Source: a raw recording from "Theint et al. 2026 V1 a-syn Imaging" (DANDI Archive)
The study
Lewy body dementias involve alpha-synuclein aggregates in cortical neurons and impaired visual perception. The authors inject primary visual cortex (V1) of Thy1-jRGECO1a mice with alpha-synuclein pre-formed fibrils, which seed aggregates, or a control solution, and image the awake mice through a cranial window over the following months.

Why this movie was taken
It is one of many recordings of spontaneous or visually evoked activity. Here the head-fixed mouse faces a black screen, 4 months after injection; no gratings are shown. The file does not say which injection it had. Upper layers of V1 are filmed. jRGECO1a brightens in neurons and their processes when they fire; it does not report aggregates. Left: fluorescence, fixed contrast. Right: same field, rise above each pixel's 30th percentile in this clip (dF/F), black 0% to white +60%; faint flickering grain is photon noise. Pixels 1.1 µm. The clip is a 59.6 s excerpt (raw frames 1417-2016 of 3000, 10 Hz), four averaged per frame, 0.4 s apart, so fast events are blurred. Frames are rigidly aligned; motion in depth remains, and bleaching is uncorrected. The picture may be rotated or mirrored.

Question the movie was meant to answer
Which neurons and processes brighten without a visual stimulus, where, how often, and separately or together?

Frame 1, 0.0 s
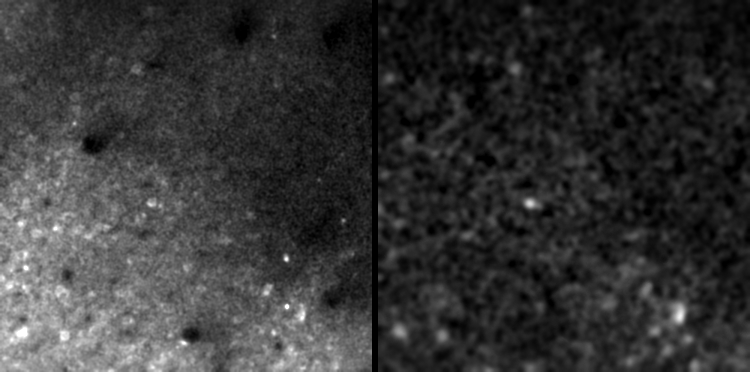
The tissue is upper-layer V1 of an awake mouse, where pyramidal neurons sit in a dense neuropil of dendrites and axons. In Thy1-jRGECO1a lines, almost only glutamatergic pyramidal neurons carry the sensor (PMC6181368). When a neuron spikes, voltage-gated channels admit calcium, which binds jRGECO1a and brightens it. In V1 of these lines the signal falls by half in only about 0.11-0.18 s (PMC6181368), so a cell that stays bright over several 0.4 s frames is probably still firing. With only a black screen to look at, firing must come mostly from recurrent cortical input, thalamic drive and arousal or movement. The recording asks how this ongoing activity is distributed four months after injection; it cannot show aggregates or which injection was given.

The labelled tissue forms a diffuse glow with small ring-like profiles, probably somata whose nuclei exclude the sensor. The compact puncta are probably sensor accumulated in lysosomes, which is known in these lines, rather than firing processes. Dark round gaps are probably blood vessels, which lack sensor.

Activity is now sparse. One ring-like cell in mid-field is well above its baseline, as is an elongated structure in the cluster near the lower right vessel, while a few other cell-sized spots are weakly raised. Most neuropil is near baseline, so no field-wide event is under way. One frame cannot tell whether these elevations are rising or decaying, or whether the active cells are linked.

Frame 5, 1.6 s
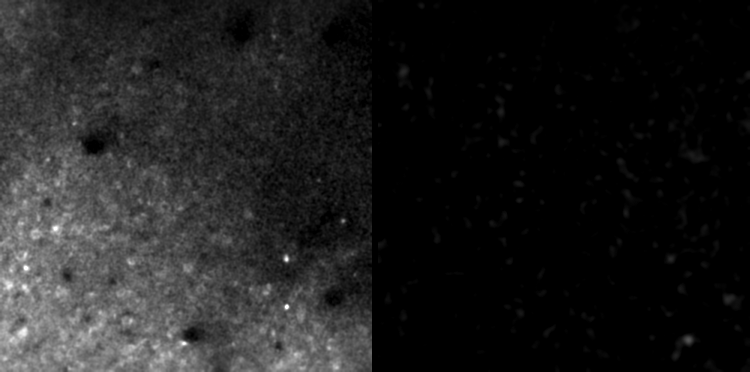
Different small groups of neurons take turns being active, and then calcium falls across the whole field. The mid-field cell and the elongated structure seen at the start fade within about 0.4-0.8 s, so those signals were near or past their peaks. By 0.8 s a scattered set of other cells has brightened, mostly between the left vessel and mid-field, with a few toward the lower right. One cell at the left far exceeds the rest, probably after a short burst, and has lost about half of its rise by 1.2 s. Shared input or arousal could recruit such a loose ensemble, but one co-occurrence, blurred over 0.4 s, does not show that the cells are connected.

At 1.6 s almost every soma and the neuropil drop together, the neuropil to about 6% below its usual level. The resting pattern of cells and vessels matches the rest of the clip as well as it does in bright moments, so a shift in depth is not evident. A brief withdrawal of shared network drive, which would empty dendrites and axons of calcium together, probably explains most of the fall.

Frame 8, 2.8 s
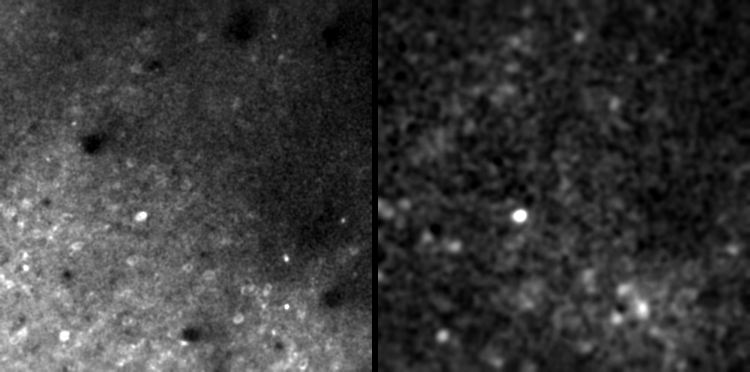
Individual neurons fire first, then a local group joins as the wider tissue recovers. At 2.0 s the field is partly back to baseline, and one cell at the far left stands out. By 2.4 s a single cell between the left vessel and mid-field has jumped to the top of the dF/F scale while its neighbours barely rise, and it is still there at 2.8 s. That abrupt, isolated rise is best explained by a strong burst. The sensor loses half its signal in under 0.2 s in these mice (PMC6181368), so a second saturated frame means that spiking continued.

At 2.8 s several ring-like somata near the lower-right vessel brighten together, and the neuropil around them rises about twice as much as the field as a whole; another cell lights up at the lower left. Shared local input probably recruits the lower-right group, and active dendrites and axons would add to the glow.

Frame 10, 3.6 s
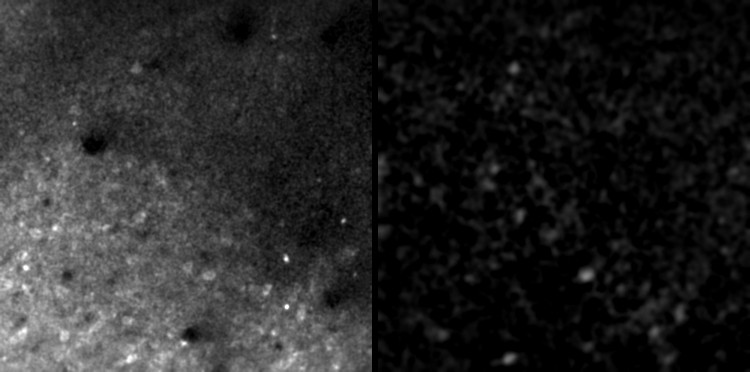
Activity passes to other neurons before the whole field dips again. By 3.2 s the isolated burster between the left vessel and mid-field has lost much of its rise while the neuropil stays up, which suggests its firing slowed or stopped and calcium is being cleared. The lower-left cell has also faded. A ring-like cell in the lower middle now brightens sharply, with another at the bottom edge. Near the lower-right vessel the first cells dim, leaving a patchy neuropil glow and one cell farther down. That turnover favours brief firing by different local cells over one sustained, synchronous event, though it does not show that one cell drives the next.

At 3.6 s somata and neuropil fall together to or below baseline. The lower-right rings and the vessels keep their usual pattern, so this probably reflects loss of shared drive more than movement out of focus. The lower-middle cell still stands out, weakly, so it may have fired a few spikes more.

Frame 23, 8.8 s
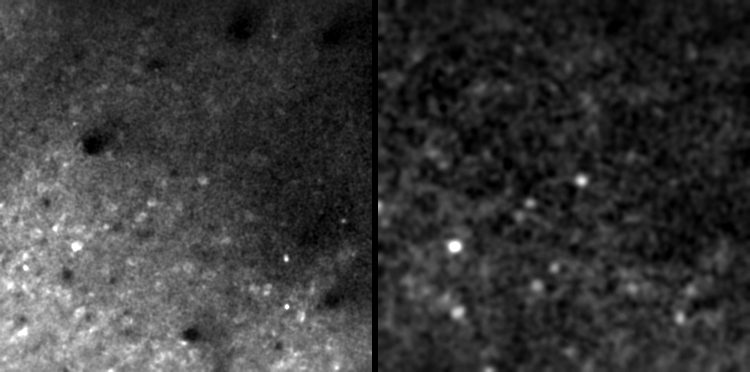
Individual neurons keep firing in turn, and now some of them fire again. At 4.0 s a neuron beside the lower-right vessel bursts almost alone and has lost more than half its rise by 4.4 s. One cell in the upper left, weakly raised at 3.6 s, stays active through 4.4 s and is brighter still at 5.2 s, which means repeated spiking rather than one brief burst. By 5.2 s a scattered group has joined it, including two neighbours between the left vessel and mid-field and a cell at the bottom edge, while the neuropil lifts modestly.

At 6.0-6.4 s one lower-left cell reaches the top of the scale, by the end with the tissue around it near or below baseline, so its burst needs no local population event. By 7.2 s its rise is gone and the neuropil has sunk to about 7% below its usual level. Cells and vessels keep their usual pattern, so this looks more like a second or so of low network drive than a depth shift.

After partial recovery at 8.0 s, a new group is active at 8.8 s. The brightest left cell and the mid-field cell were also raised together at 5.2 s, but the left cell's neighbour does not return. Shared input could re-recruit this pair, though two coincidences could be chance.

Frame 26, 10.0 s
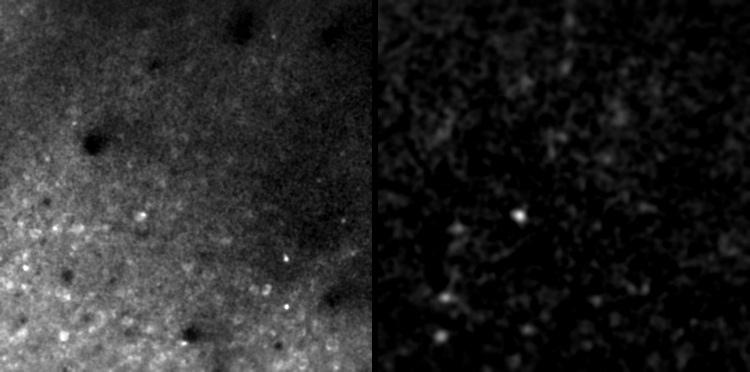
A local population around the lower-right vessel joins in briefly, and then activity passes to single cells elsewhere. At 9.2 s several somata there brighten with the surrounding neuropil, while the left and mid-field pair stays high. As at 2.8 s, the neuropil near that vessel rises about twice as much as the field, which suggests recurring shared input to this patch. By 9.6 s it has mostly faded, leaving two adjacent ring-like cells and a few others raised.

The pair has also lost more than half of its rise by 9.6 s. The sensor halves in under 0.2 s in this kind of mouse (PMC6181368), so clearance after spiking stops is enough to explain that fall. Meanwhile the neuron between the left vessel and mid-field that burst at 2.4 s, raised to a lesser degree at 8.8-9.2 s, brightens further, probably as its firing intensifies, and a lower-left cell brightens.

At 10.0 s neuropil and most somata drop as in earlier dips, with no sign of lost focus. Those two cells remain raised, so they probably keep spiking while the shared drive falls.

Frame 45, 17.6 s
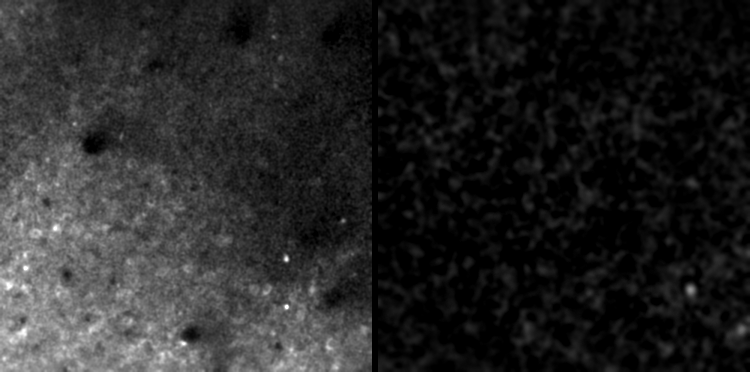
The network moves from single-cell bursting through a loosely shared rise into a lull. At 10.8 s the upper-left neuron beside a small vessel, the one active at 5.2 s, bursts again; it is still bright at 11.2 s and off by 11.6 s, a brief, private burst. The neuropil around it is about 7% above its usual level at 10.8 s while the lower field is about 5% below. The resting pattern of cells stays matched in both halves, so drive probably differs between regions. Single cells near the lower-right vessel and right edge fire at 12.4-12.8 s, and by 13.6 s scattered cells are raised, including one at the left, one in mid-field and several near the lower-right vessel and bottom edge.

At 15.2 s neuropil lifts widely but modestly with a partly different set of somata, suggesting shared cortical or arousal-related drive. One cell between the left vessel and mid-field is weakly raised on and off from 13.6 to 16.4 s, probably through repeated spiking.

At 16.8-17.2 s the field sinks about 7% below its usual level with hardly any active soma. By 17.6 s it is back at baseline, with only a neuron beside the lower-right vessel clearly active. Cells and vessels stay in register, so this is probably a real lull.

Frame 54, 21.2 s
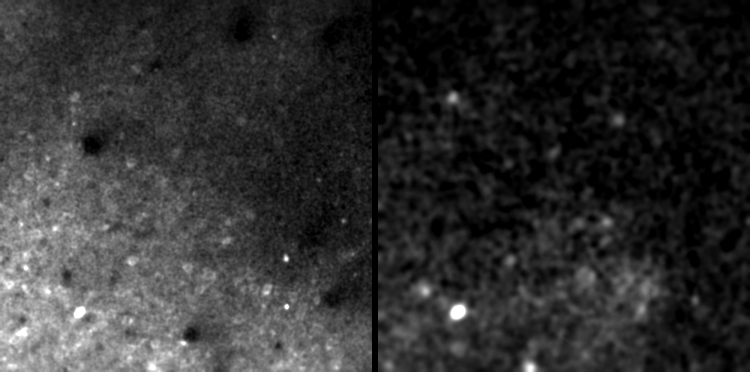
The network comes out of its lull in small, changing groups, then a strong single-cell burst appears beside a recruited local patch. At 18.0 s a scattered set fires, including cells below the left vessel and one near the lower-right vessel. At 18.8 s the neuropil of the upper right rises about 9% while the lower field sinks slightly; the resting pattern of cells does not change, so regional drive explains this better than a tilt. At 19.6 s the balance reverses, with two lower-middle neurons and several cells near the lower-right vessel active together.

By 20.0 s another scattered set is active, including cells in the upper left, mid-field and beside the lower-right vessel; most have faded by 20.8 s, as expected for brief firing. One neuron above the left vessel is raised at 19.2 s, near baseline at 20.0 s, then up again at 20.8-21.2 s, so it fires repeatedly.

At 21.2 s a lower-left neuron, quiet 0.4 s earlier, saturates the scale, best explained by a burst. Neuropil and somata near the lower-right vessel rise too, as at 2.8 and 9.2 s though less strongly, which supports recurring shared input there.

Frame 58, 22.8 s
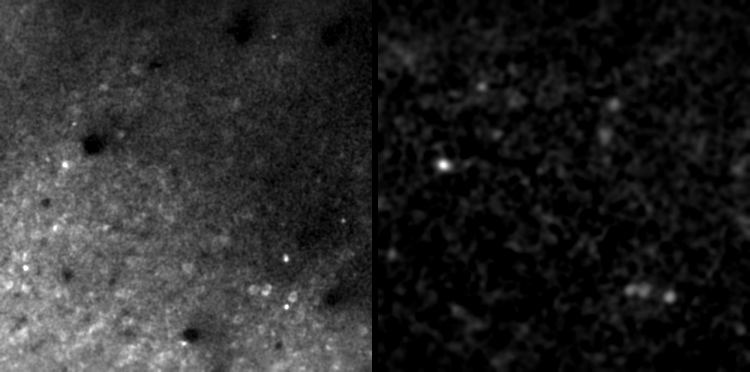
The lower-left neuron's burst tapers off, while the lower-right recruitment passes from shared neuropil to individual cells. The burster stays saturated at 21.6 s, dims steadily through 22.0 and 22.4 s, and is near baseline by 22.8 s. Clearance alone would take half the signal in under 0.2 s in these mice (PMC6181368), so a fall spread over 1.2 s probably means its spiking slowed gradually.

Near the lower-right vessel, the diffuse glow gives way by 21.6 s to several discrete somata. One lower cell persists at 22.0 s, then a ring-like cell closer to the vessel peaks at 22.4 s, so members fire at staggered times even if they share input. Meanwhile a scattered left and lower set rises briefly at 22.0 s, and a few upper cells at 22.4 s.

At 22.8 s one neuron just below the left vessel jumps abruptly, probably bursting, as the lower neuropil drops. Both regions keep their usual pattern of cells and vessels, so the shared drive is probably waning.

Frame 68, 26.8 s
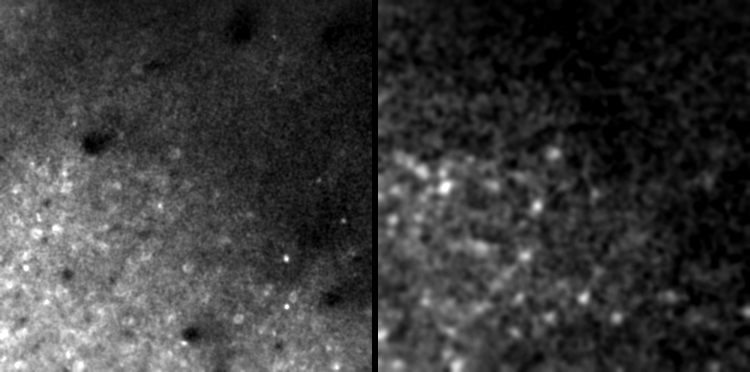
The network passes from scattered firing through a local recruitment into a lull, then into the broadest shared activation so far. The burster below the left vessel is quiet by 23.6 s, when a few separate cells are weakly raised instead. At 24.0 s the ring-like lower-middle neuron that fired at 3.2 s saturates again, and neuropil toward the lower-right vessel and bottom edge rises far more than the field, again suggesting shared input to that patch. By 24.8 s both have gone; the neuron loses about half its rise in the first 0.4 s, as expected from calcium clearance.

Only isolated cells stand out through 26.0 s, with neuropil below its usual level. Left and lower neurons begin to brighten at 26.4 s, and at 26.8 s many of them are active together with the neuropil between them, several strongly, while the upper right stays near baseline. More somata are active at once than their separate rates would produce by chance, so synchronous recurrent or arousal-related drive probably recruits them, with dendrites and axons adding to the glow. The resting pattern of cells and vessels also begins to change, so the focal plane has probably moved with the animal. That could sharpen the regional boundary, but newly bright somata favour real firing.

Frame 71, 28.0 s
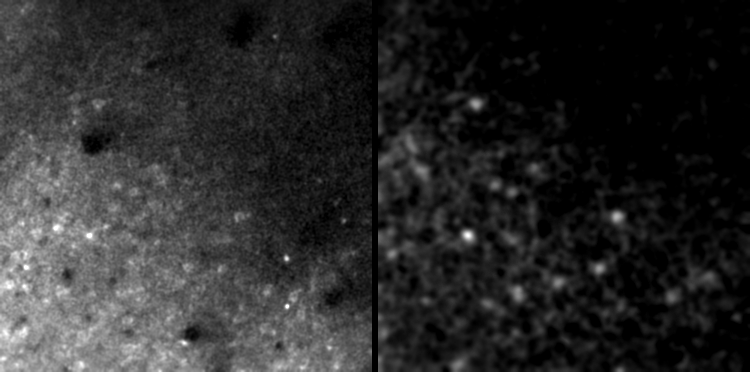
The broad activation breaks up into individual neurons firing at staggered times as the shared drive wanes. Neuropil on the left falls from 26.8 to 28.0 s, and the strongest cell at 26.8 s is already decaying by 27.2 s. Its left neighbour peaks at 27.2 s and then fades, so even cells recruited together end their firing separately.

Other neurons are still rising as the background falls. A cell toward the lower-right vessel peaks at 27.6 s. A left-lower neuron, raised at 27.6 s, is strongly active at 28.0 s, while a ring-like cell right of mid-field newly brightens. These rises against a falling background favour real bursts over focus alone.

Above the left vessel, a neuron stays raised from 27.2 to 28.0 s. It lies about 25 µm from the one that fired at 19.2-21.2 s, so it is a separate cell joining in. The match of cells and vessels to the rest of the clip is now clearly poorer, so depth motion probably contributes to the upper right falling below baseline.

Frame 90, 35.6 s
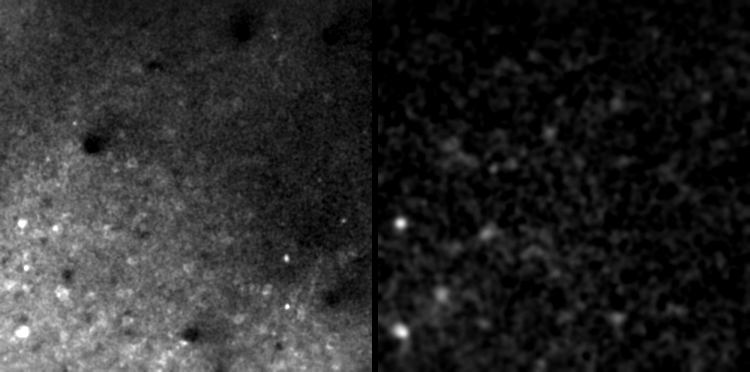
Firing shifts from an upper-left group to a field-wide quiet, then through a regional rise to separate bursts at the left edge. The neuron above the left vessel bursts strongly from 28.4 s, just as most neuropil falls. By 29.2 s four cells spread from the upper-left corner to below the left vessel are bright, and the cell right of mid-field is still raised. Cells and vessels still match the rest of the clip poorly, so depth motion may bring some of these cells into view. Most have faded by 30.4 s.

At 32.0 s neuropil is about 11% below its usual level, yet one neuron between the left vessel and mid-field stands out. It is lost at 32.4-32.8 s, when the fall reaches 14%, the deepest of the clip. A slight mismatch in the pattern of cells means focus may contribute, but waning drive probably contributes most. The neuron returns at 33.2 s, peaks at 33.6 s with several cells nearby and below it, and is still raised at 34.4 s, so it fires in two bouts. At 33.6-34.0 s the upper field's neuropil rises by up to 13% with a few upper cells, while the lower field stays low, probably a regional drive.

By 35.6 s the neuron is near baseline, and two left-edge neurons, quiet at 34.4 s, are strongly active. The neuropil stays near baseline, so these bursts need little widespread drive.

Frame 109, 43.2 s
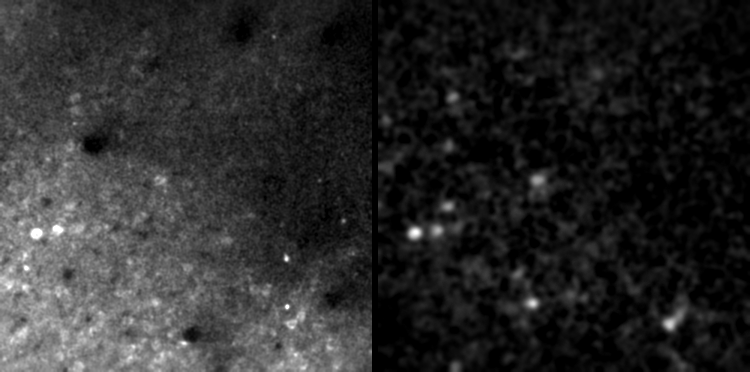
Left-side neurons fire in repeated bursts, but with changing partners. The two left-edge cells active at 35.6 s have largely faded by 36.8 s, when several cells below the lower-right vessel brighten with surrounding neuropil, again suggesting local shared input.

By 38.0 s the lower left-edge cell is strongly active again and is still bright at 39.2-40.4 s, far longer than the sensor needs to clear, so it keeps spiking. A different left neuron saturates at 38.0 s, a little inward from the silent upper left-edge cell; it is the one that burst at 0.8 s. It is quiet at 39.2 s and active again at 39.6-40.4 s. The neuron between the left vessel and mid-field that burst at 2.4 and 9.6 s also fires at 39.2-40.4 s, along with other scattered cells and a modest lift of neuropil. These shifting pairings argue against a fixed pair driving each other.

After weak activity at 40.8-42.0 s, the inward neuron bursts again at 43.2 s, now with close neighbours, a mid-field cell and an elongated source near the lower-right vessel, which could be adjacent somata or a soma and process. Neuropil is near baseline and the pattern of cells and vessels is unchanged, so sparse local firing fits best.

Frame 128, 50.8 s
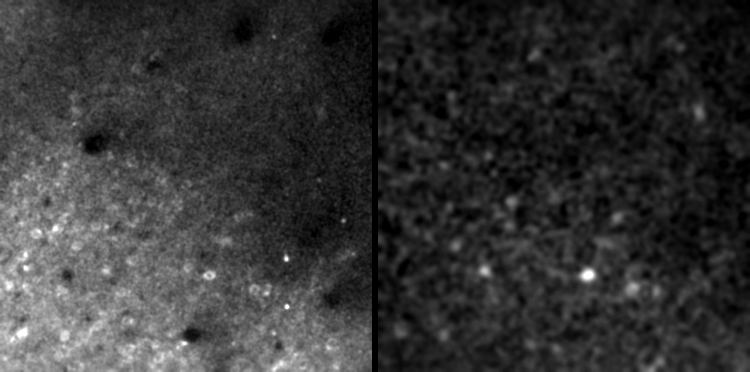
Activity first collapses across the field, then passes to other, mostly separate neurons. At 43.6-44.0 s neuropil falls abruptly to about 10% below its usual level and the left-side group is lost. The cells and vessels stay largely in register, so a withdrawal of shared drive, with calcium clearing in a fraction of a second, probably explains most of it. By 44.4 s the upper field has recovered but the lower field is still low. A neuron near the lower-right vessel bursts at 45.2 s and is still active at 45.6 s, when two neurons just below the left vessel join; they fade by 47.2 s, when a cell in the lower-left corner takes over.

At 48.4 s one close neighbour of the 43.2 s left burster is active again without it, further weakening the idea of a fixed ensemble. At 49.2 s a lower-left neuron saturates, the one that burst at 6.4 s, together with a lower-middle cell, and a scattered set is raised at 49.6 s.

By 50.8 s the lower-middle neuron that burst at 3.2 and 24.0 s, near baseline 0.4 s before, saturates the dF/F scale for the third time. Its distinct ring places the calcium signal in somatic cytoplasm around a dim nucleus. Neuropil lifts modestly across the whole field, so weak shared drive accompanies the burst, but its neighbours, including two adjacent ring-like cells toward the lower-right vessel, are far less active.

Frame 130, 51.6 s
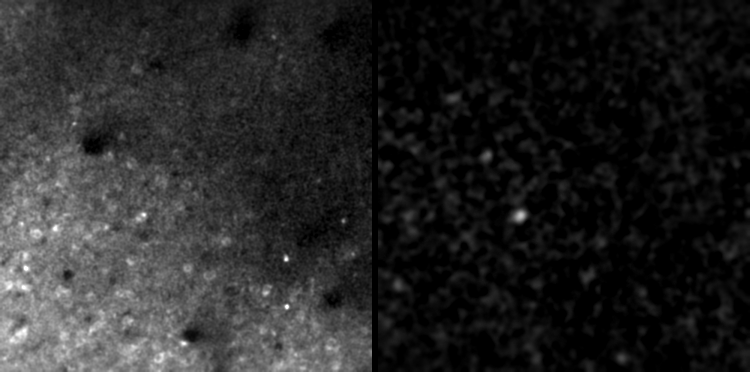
The lower-middle neuron's burst ends, and as the network around it falls quiet a different neuron fires alone. The burster has lost more than half of its rise by 51.2 s and is only a faint residue at 51.6 s, which fits calcium clearance soon after spiking stopped. The neuropil sinks stepwise over the same 0.8 s while cells and vessels keep their usual pattern, so shared drive is probably waning as well.

Several left and mid-field cells are weakly raised at 51.2 s, and one in the lower left stands out briefly before fading. At 51.6 s a neuron between the left vessel and mid-field, near baseline 0.4 s earlier, jumps while most tissue is close to baseline. It is the cell that burst at 2.4, 9.6 and 39.2 s, so this is another private burst by a repeatedly active neuron, each time with different company. A weaker cell beside the left vessel also rises.

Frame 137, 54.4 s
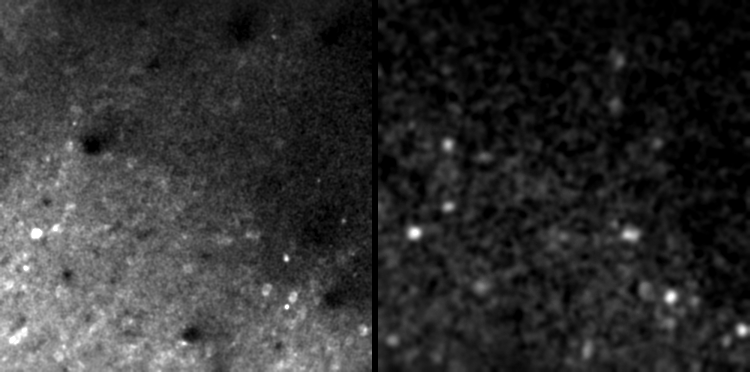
The network climbs out of a field-wide dip, with the cells near the lower-right vessel recruited in sequence before neurons elsewhere join. The neuron between the left vessel and mid-field brightens further at 52.0 s while the tissue around it falls, supporting a private burst. It is lost by 52.4 s, as expected if spiking stops, because in these mice the sensor halves in under 0.2 s (PMC6181368). The neuropil is then 4-5% below its usual level over most of the field, with cells and vessels still in register.

Neuropil recovers first toward the bottom and lower right, by 52.4-52.8 s. At 53.2 s the upper-left neuron that burst at 5.2 and 10.8 s fires again. Near the lower-right vessel, one soma peaks at 53.6 s and fades as its neighbour climbs from 54.0 s to saturation at 54.4 s; a right-edge cell rises over the same period. These opposite, staggered changes favour real firing under shared local drive, though they do not show a chain of excitation. A source farther up is active at 53.2 s and again, more strongly, at 54.4 s.

At 54.4 s a left neuron, quiet 0.4 s earlier, saturates and others near the left vessel join. It is the inward cell that burst at 38.0 and 43.2 s. Neuropil lifts modestly too, so weak shared drive may now span the field.

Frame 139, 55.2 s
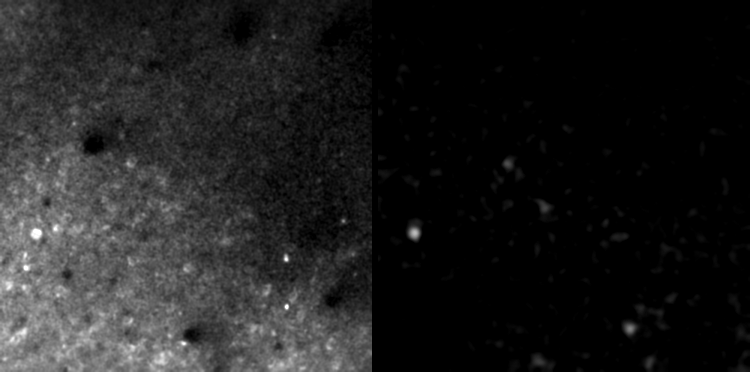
The brief shared drive fades and the neuropil falls below baseline, while one left neuron fires again. By 54.8 s neuropil is falling across the field and the source above the lower-right group has shrunk to a faint streak. The bright soma near the lower-right vessel and the right-edge cell stay strongly raised, so they probably keep spiking, while a neighbour below and beside that soma briefly brightens.

At 55.2 s both cells are lost and almost everything lies below baseline, the neuropil by about 6%. The rings and vessels match the rest of the clip as well as before. In these mice 0.4 s is more than two half-decays of the sensor, so the end of firing explains these losses without a depth shift.

The left neuron that saturated at 54.4 s is only weakly raised at 54.8 s and strongly raised again at 55.2 s, against the falling field. With so fast a sensor, two separate bursts fit. A newly raised cell below the lower-right group and a weak mid-field ring, already visible at 54.8 s, are probably firing too.

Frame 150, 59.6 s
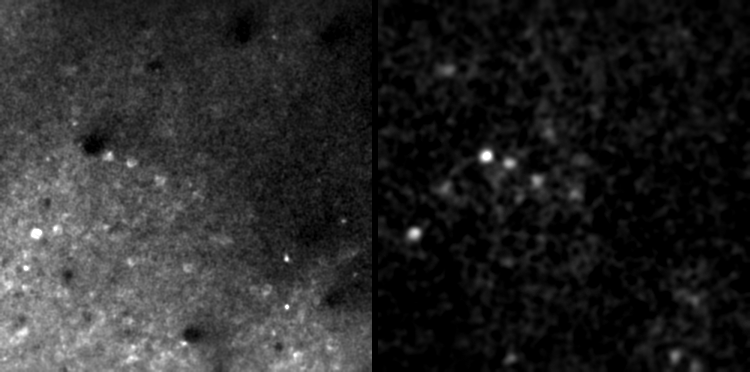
The left neuron keeps firing in separate bouts, and the clip ends with a small group beside the left vessel joining it. This neuron is near baseline at 56.0 s, is strongly active at 56.8 s with several cells near the lower-right vessel, stays so at 57.2 s while the rest of the field falls, and is fading at 57.6 s. At 58.8 s activity is almost absent, yet the neuron's dim ring is visible, so its renewed rise from 59.2 to 59.6 s is best explained by spiking rather than by entering focus. The bouts recur every one to three seconds here, although the same cell is silent for many seconds at other times.

At 59.6 s a row of neurons running from the left vessel toward mid-field also brightens, most strongly beside the vessel, where one cell began to rise 0.4-0.8 s earlier. Shared local input probably recruits them with little neuropil rise. The lower field is only slightly below its usual level and the cells stay in register, so tilt is unlikely to produce the row. Across the clip, sparse individual bursts with changing partners dominate, punctuated by brief local recruitment, particularly near the lower-right vessel.

